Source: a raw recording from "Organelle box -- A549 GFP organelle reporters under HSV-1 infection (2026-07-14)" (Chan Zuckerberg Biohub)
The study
Live A549 human lung adenocarcinoma cells, each well carrying one GFP-tagged organelle marker, were left uninfected or given mCherry-tagged herpes simplex virus 1 (HSV-1) at MOI 3 and imaged by spinning-disk confocal.

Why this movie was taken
It is one of 32 infected fields with this marker (18 are uninfected controls), from a collection comparing organelle reporters with and without virus. Nobody chose it for what it shows; it may be uneventful. Top left: GFP, labelled ATG101 (autophagosome formation sites), but the name is doubtful: the pattern matches EDC4 (P-bodies) on other plates, so lines may have been swapped. Top right: label-free phase. Bottom left: viral mCherry, which fills infected cells. Bottom right: Hoechst (DNA). GFP is a maximum projection that may miss part of the cells' depth; the others are single planes. Six frames at 0, 3, 6, 9, 12 and 15 h after virus addition; 0.351 µm per pixel. Contrast is fixed, gamma 0.7; bright parts can saturate. Bleaching, drift and focus are uncorrected. Cells can move, divide or detach unseen between frames.

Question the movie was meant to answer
Do the GFP pattern, cell shape, viral mCherry and nuclear DNA stain change over 15 h after virus addition, and if so when and in which cells?

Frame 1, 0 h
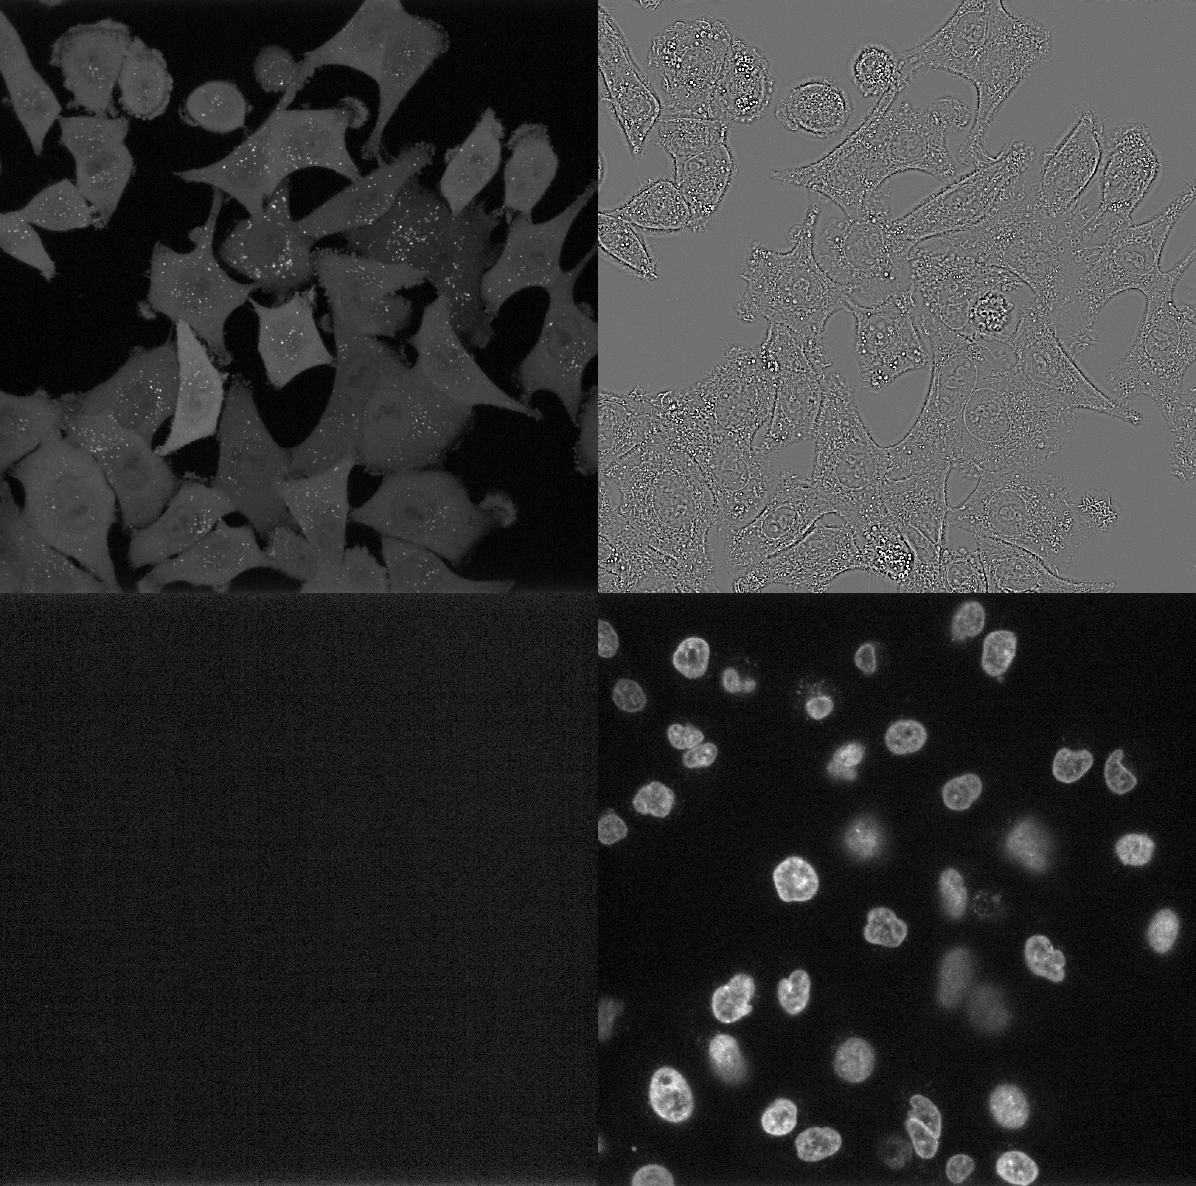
A549 cells are epithelial-like lung tumour cells, here growing as a patchy layer and facing HSV-1 at about three infectious units per cell on average. In other work, incoming capsids travel along microtubules to nuclear pores and release DNA into the nucleus. Viral genes then switch on in a cascade, replication compartments displace host chromatin, and cells often round up. mCherry should report which cells reach viral gene expression.

The tagged protein's identity matters. ATG101 belongs to the ULK1 complex that starts autophagosomes, a pathway HSV-1 restrains partly through ICP34.5 binding Beclin 1. EDC4 scaffolds mRNA decapping in P-bodies, and would bear on RNA turnover, which the viral nuclease vhs accelerates.

At 0 h no cell shows mCherry above background, as expected before viral genes are expressed; this says nothing about whether virions have bound. Most cells are spread and attached, with tapered extensions. The tagged protein is both diffuse in the cytoplasm and gathered into small discrete puncta, whose number varies between neighbours, as does expression level. Such puncta fit either identity. Most nuclei have textured chromatin with darker areas, probably nucleoli, and several are lobed. A few cells are already rounded or granular with small or fragmented nuclei, so some stress or death predates any viral effect.

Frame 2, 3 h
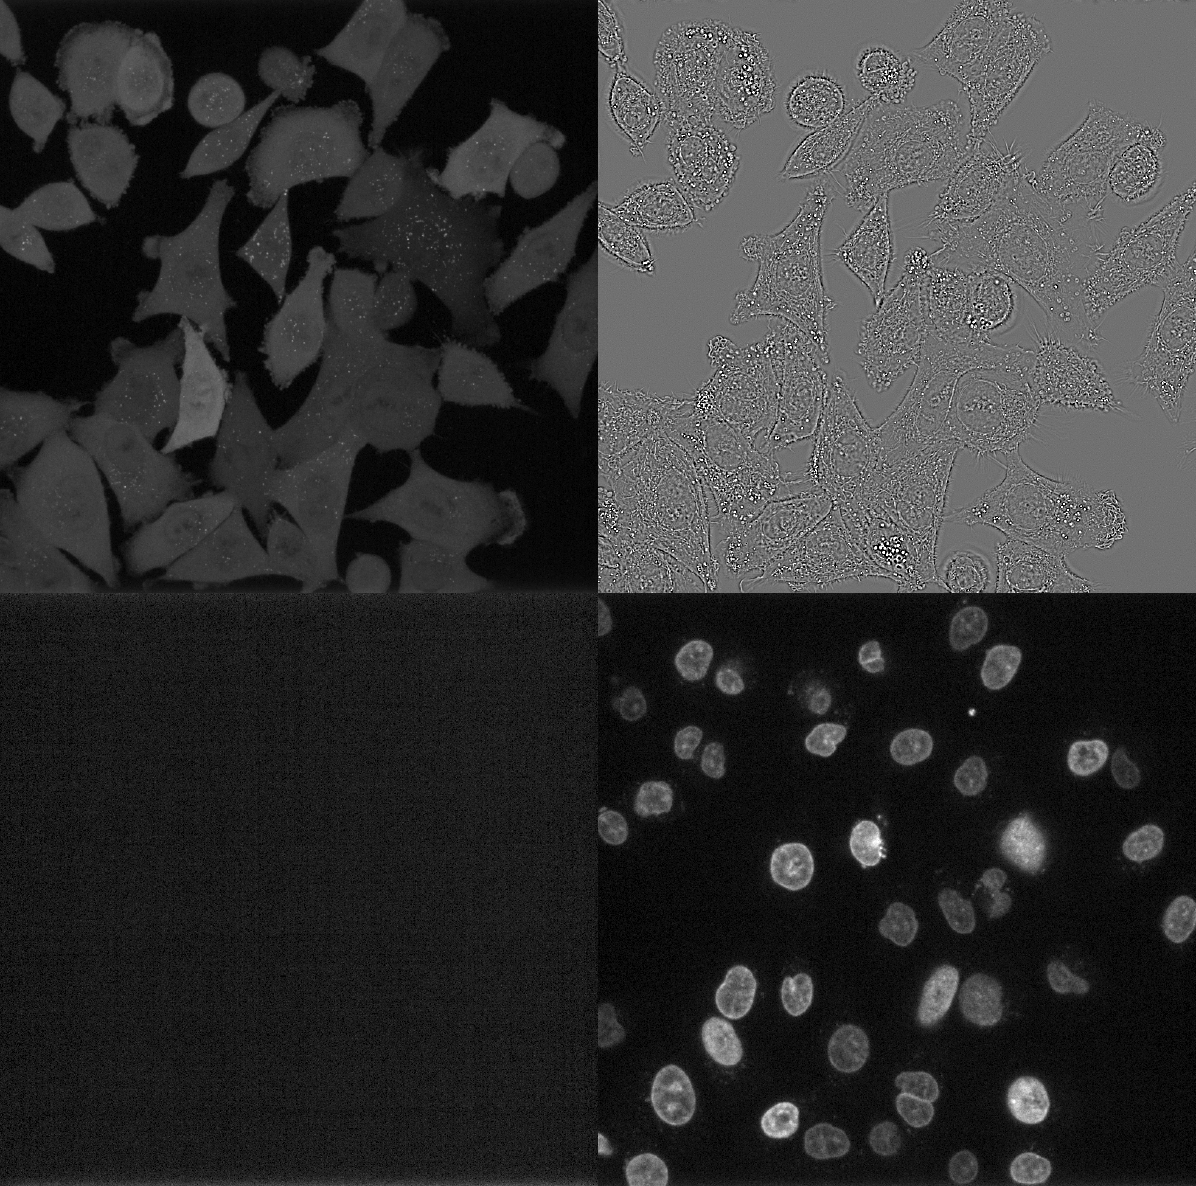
The cells are still before detectable mCherry expression: none rises above background at 3 h, so infected and uninfected cells cannot yet be told apart. In other work immediate-early and early HSV-1 proteins are often present by now, so the reporter probably lags the first viral genes.

Many cells show fewer or fainter puncta of the tagged protein, while one weakly expressing spread cell keeps many bright ones, so the loss is uneven. Three uninfected fields lose puncta in the same interval at least as strongly, so virus is not needed to explain it. Handling, a change of medium or early bleaching are likelier; if these are P-bodies they may be dispersing as translation recovers, and if autophagosome sites, initiation may be falling.

The cells remain motile, retracting and re-extending, and a few more are rounded. The layer covers slightly less area than at 0 h (about 58% against 61%), whereas the uninfected fields have already spread by 5-12 percentage points, so spreading may be failing before any reporter appears. Several nuclei look smoother, with less obvious dark areas and lobes. Some blurred nuclei are now sharp, so focus contributes, and early viral remodelling of chromatin is not established.

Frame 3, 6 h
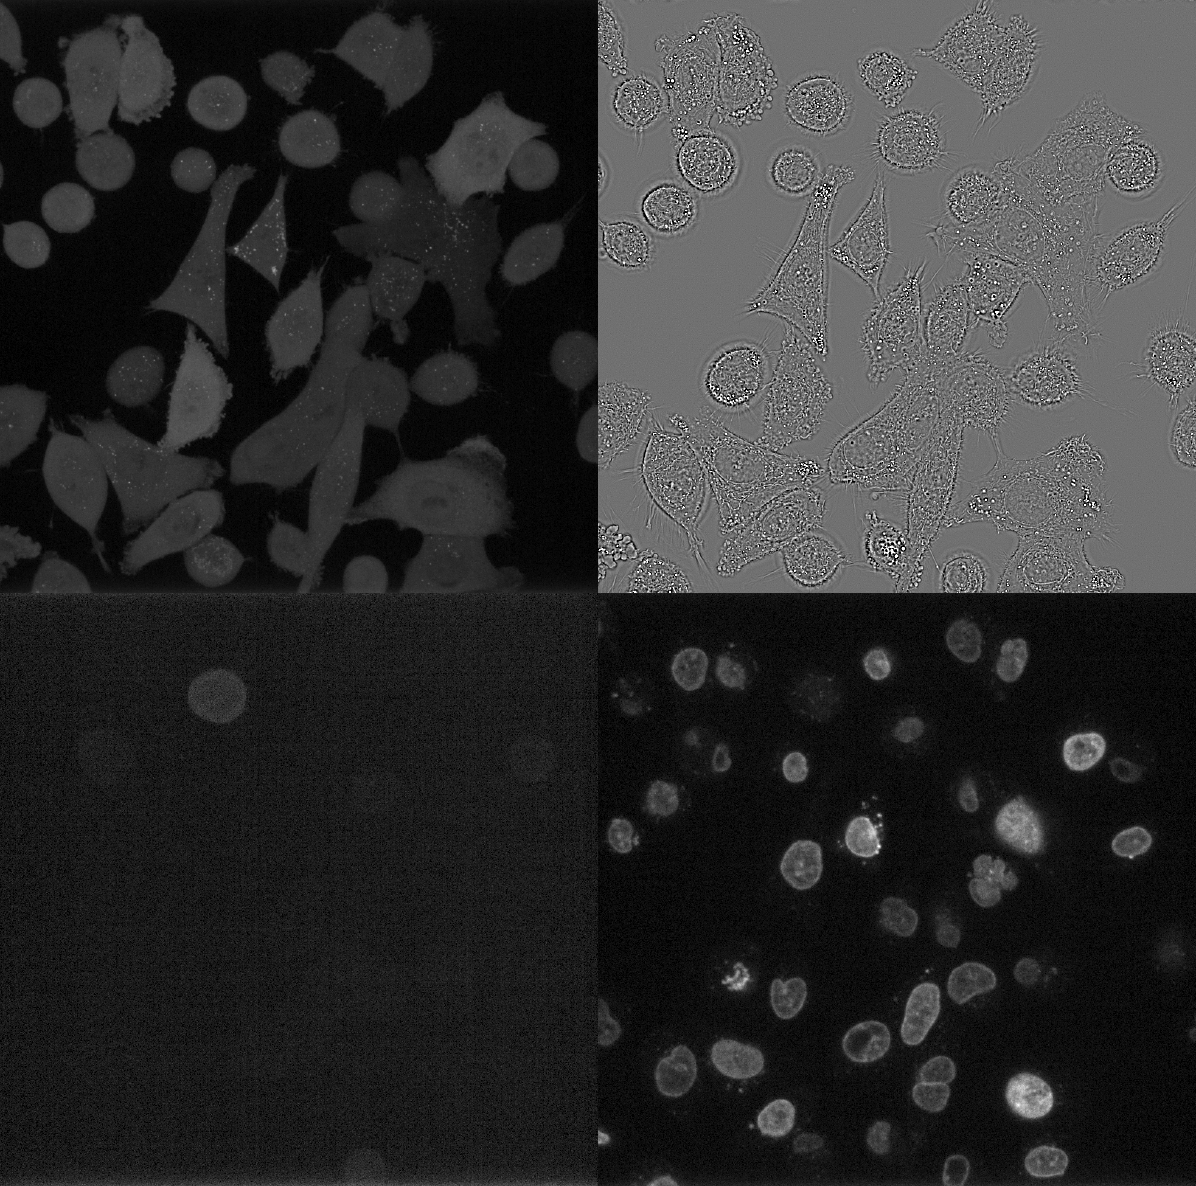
Viral gene expression has become detectable between 3 and 6 h, starting unevenly: one rounded cell carries clear mCherry, and a few other rounded cells are just above background. So, at the limit of detection, are a large spread cell and its attached neighbour, so onset is not confined to rounded cells. The brightest was already round at 3 h, so its rounding preceded visible reporter.

Many more cells have pulled in their edges and rounded, most still without mCherry; cover has dropped to about 45% while uninfected fields keep spreading to about 70%. The retraction therefore probably depends on infection, including in cells below detection. In other work the viral nuclease vhs and host shutoff reduce integrin and matrix genes by 8 h (PMC7925104). At least one rounded cell is instead in mitosis, with condensed chromosomes and no nuclear outline.

Hoechst is faint and speckled in the brightest mCherry cell and rim-like in several faintly positive ones. The large spread cell contains two nuclei, one hollowing to a rim and one filled. Their cytoplasms were separate neighbours with a visible border and unequal GFP at 3 h and are now continuous, so the cells have probably fused, though overlap is possible. Puncta of the tagged protein persist in several mCherry-negative cells, while the brightest mCherry cell retains few.

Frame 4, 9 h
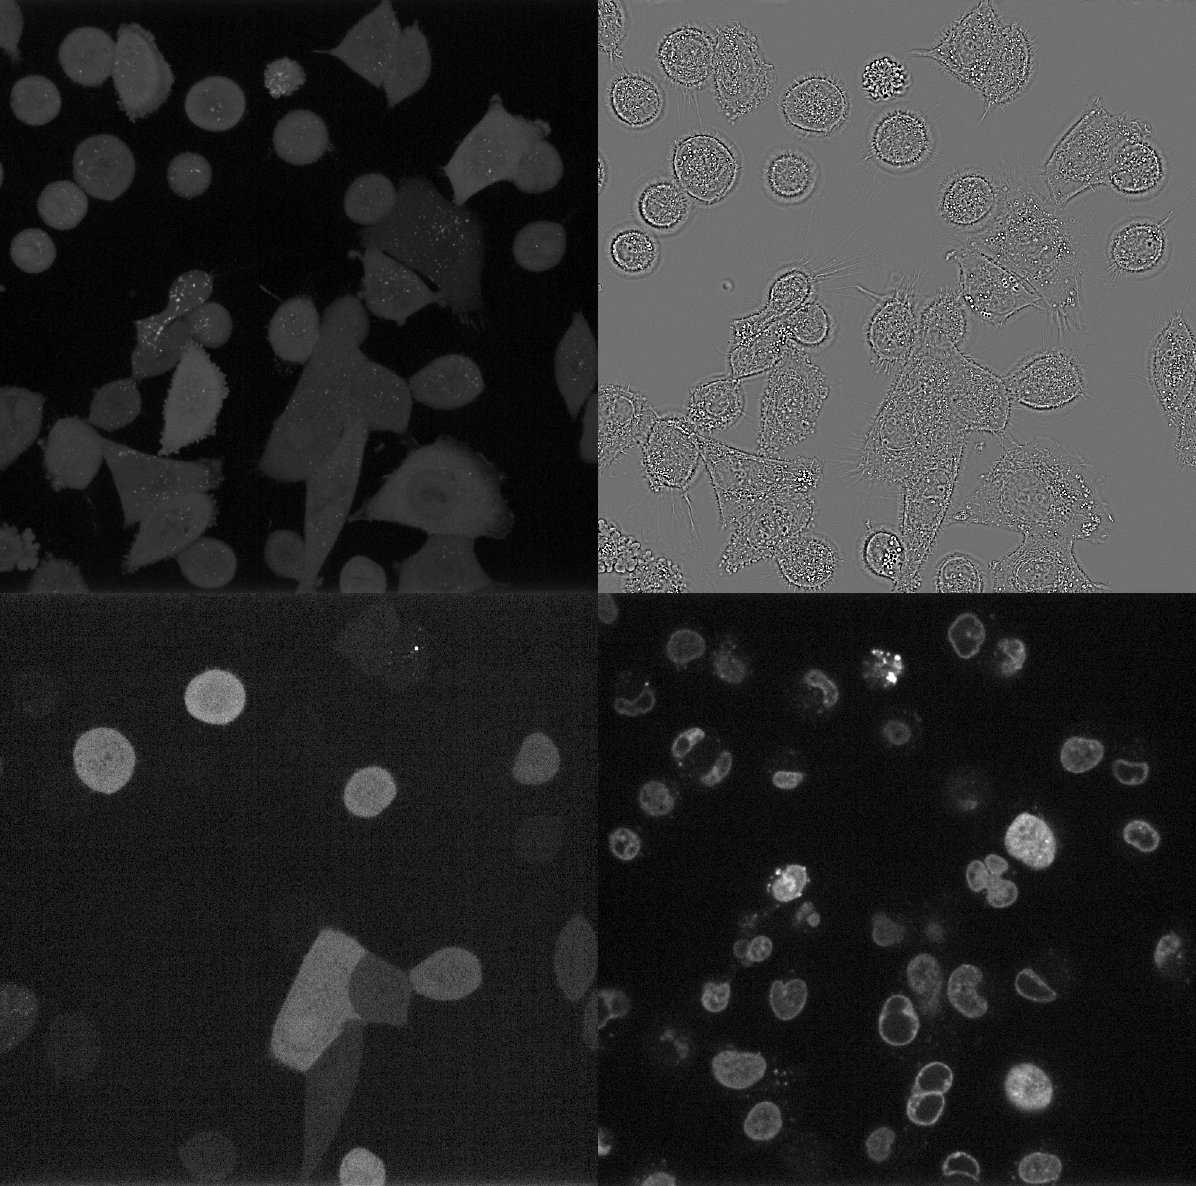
HSV-1 gene expression spreads through much of the layer between 6 and 9 h, to about a third of the cell area. The brightest rounded reporter cell intensifies about fivefold, faintly positive cells become clearly positive, and several previously dark cells switch on, including faintly a touching pair near the dying cell. Levels vary widely even between touching neighbours, so timing or genome dose probably differs. Three hours is short for a second infection round, so most are probably first-round infections. The large spread cell is now bright and its spindle-shaped neighbour positive, so rounding is not required for the reporter to rise.

Hoechst has shifted to rims or crescents around dark interiors in many mCherry-positive cells; the spindle cell's paired nuclear profiles were filled at 6 h. Uninfected nuclei almost never look like this, which strengthens the case for viral replication compartments displacing chromatin, as in other work (PMC6832731). Within the bright spread cell one nucleus is an open rim and the other still filled, so nuclei sharing a cytoplasm advance at different rates. The weakly expressing spread cell stays mCherry-negative, with a filled nucleus and persistent puncta, but some positive cells retain puncta too.

The mitotic cell has been replaced by what are probably its two smaller daughters, joined by a thin bridge. An mCherry-negative cell has shrunk and blebbed, with bright condensed DNA fragments, probably apoptosis; undetected infection remains possible.

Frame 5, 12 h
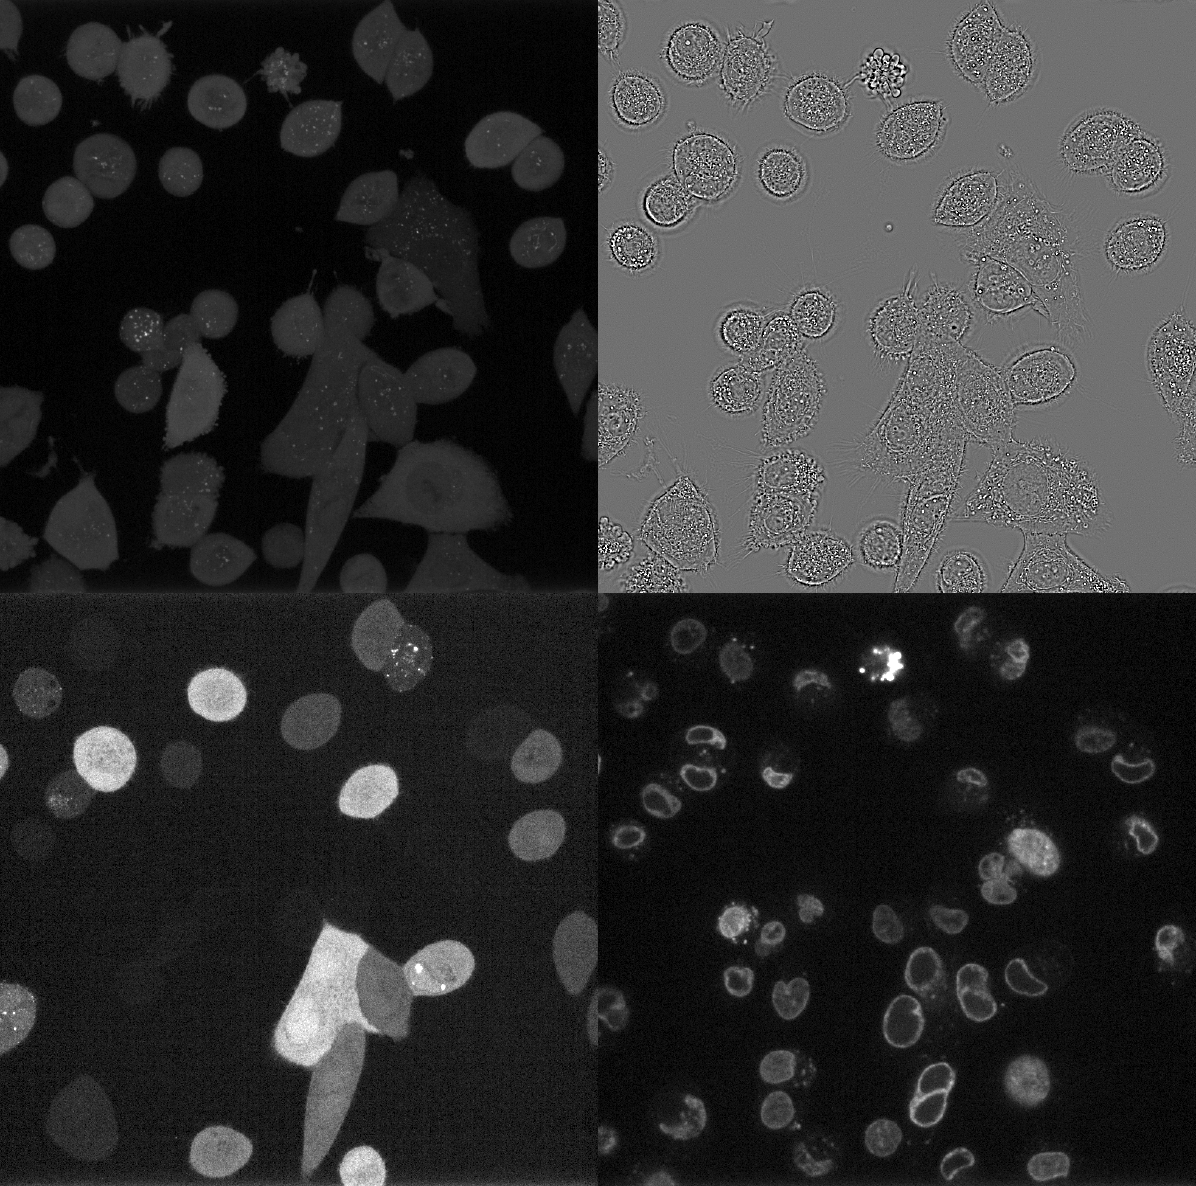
Viral expression deepens and spreads to over half the cell area: nearly every cell positive at 9 h is brighter, the pair near the apoptotic cell about fivefold, and more switch on, including the two probable daughters of the mitotic cell, just above background. Late starters may have received fewer genomes or been infected by first progeny; timing cannot separate these.

In the brightest spread cell, mCherry is now higher in both nuclei than in the cytoplasm around them, and the second nucleus, filled at 9 h, has also become a rim, so the reporter reaches the space chromatin vacated. Rims sharpen in other positive cells, including its intermediate-level neighbour, fitting growing replication compartments. Of two large spread cells with filled nuclei, one stays mCherry-negative; the weakly expressing one is barely above background.

Bright mCherry foci, first seen in one of the pair at 9 h, multiply there and appear in a few other positive cells, probably lysosomal reporter or aggregates; some have little diffuse signal.

A spread cell has rounded with only faint mCherry, while a round one became teardrop-shaped as it turned positive, so shape tracks infection loosely from cell to cell. GFP puncta persist in many positive cells, arguing against wholesale loss upon infection.

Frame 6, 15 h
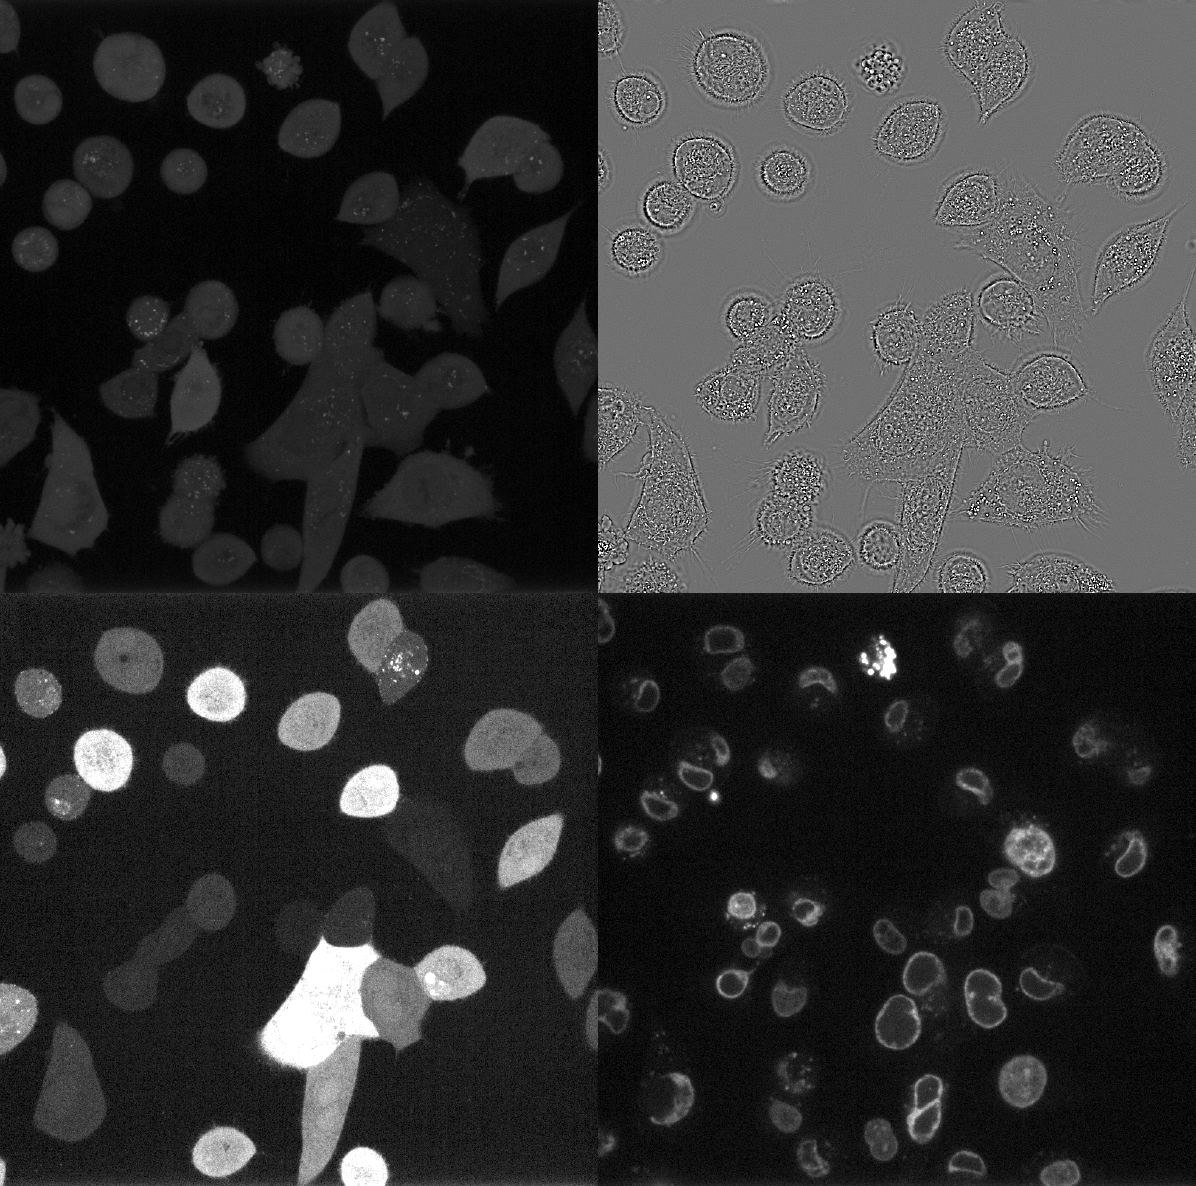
HSV-1 expression reaches about four fifths of the cell area at 15 h: cells positive at 12 h brighten, and a chain of three touching cells rises from barely detectable to clear, with the two probable mitotic daughters at matching levels. The weakly expressing spread cell, barely detectable at 12 h, gains clear mCherry as its evenly filled nucleus becomes patchy with denser edges. That links chromatin rearrangement to reporter rise in a cell that stays flat, and it still keeps some puncta. The other large spread cell remains negative with a filled nucleus.

Two neighbours, one barely positive and one dark at 12 h, are now a single large round outline with evenly spread mCherry and two nuclei, one rimmed and one filled. It is about 25 µm across, against about 20 µm for the round partner before. This is probably cell fusion, which HSV-1 glycoproteins can drive (PMC8472851), though overlap is not excluded.

Diffuse tagged protein is now about 40% below its starting level, also falling in mCherry-negative cells; uninfected fields change by only about a tenth. Bleaching alone is therefore unlikely, and host shutoff may stop its replacement.

Several infected cells become tapered or elongated again, so rounding is reversible, not a steady endpoint. An mCherry-negative cell has blebbed, with speckled Hoechst, probably dying. mCherry foci enlarge in one positive cell. The brightest cell saturates, hiding its nuclear enrichment.

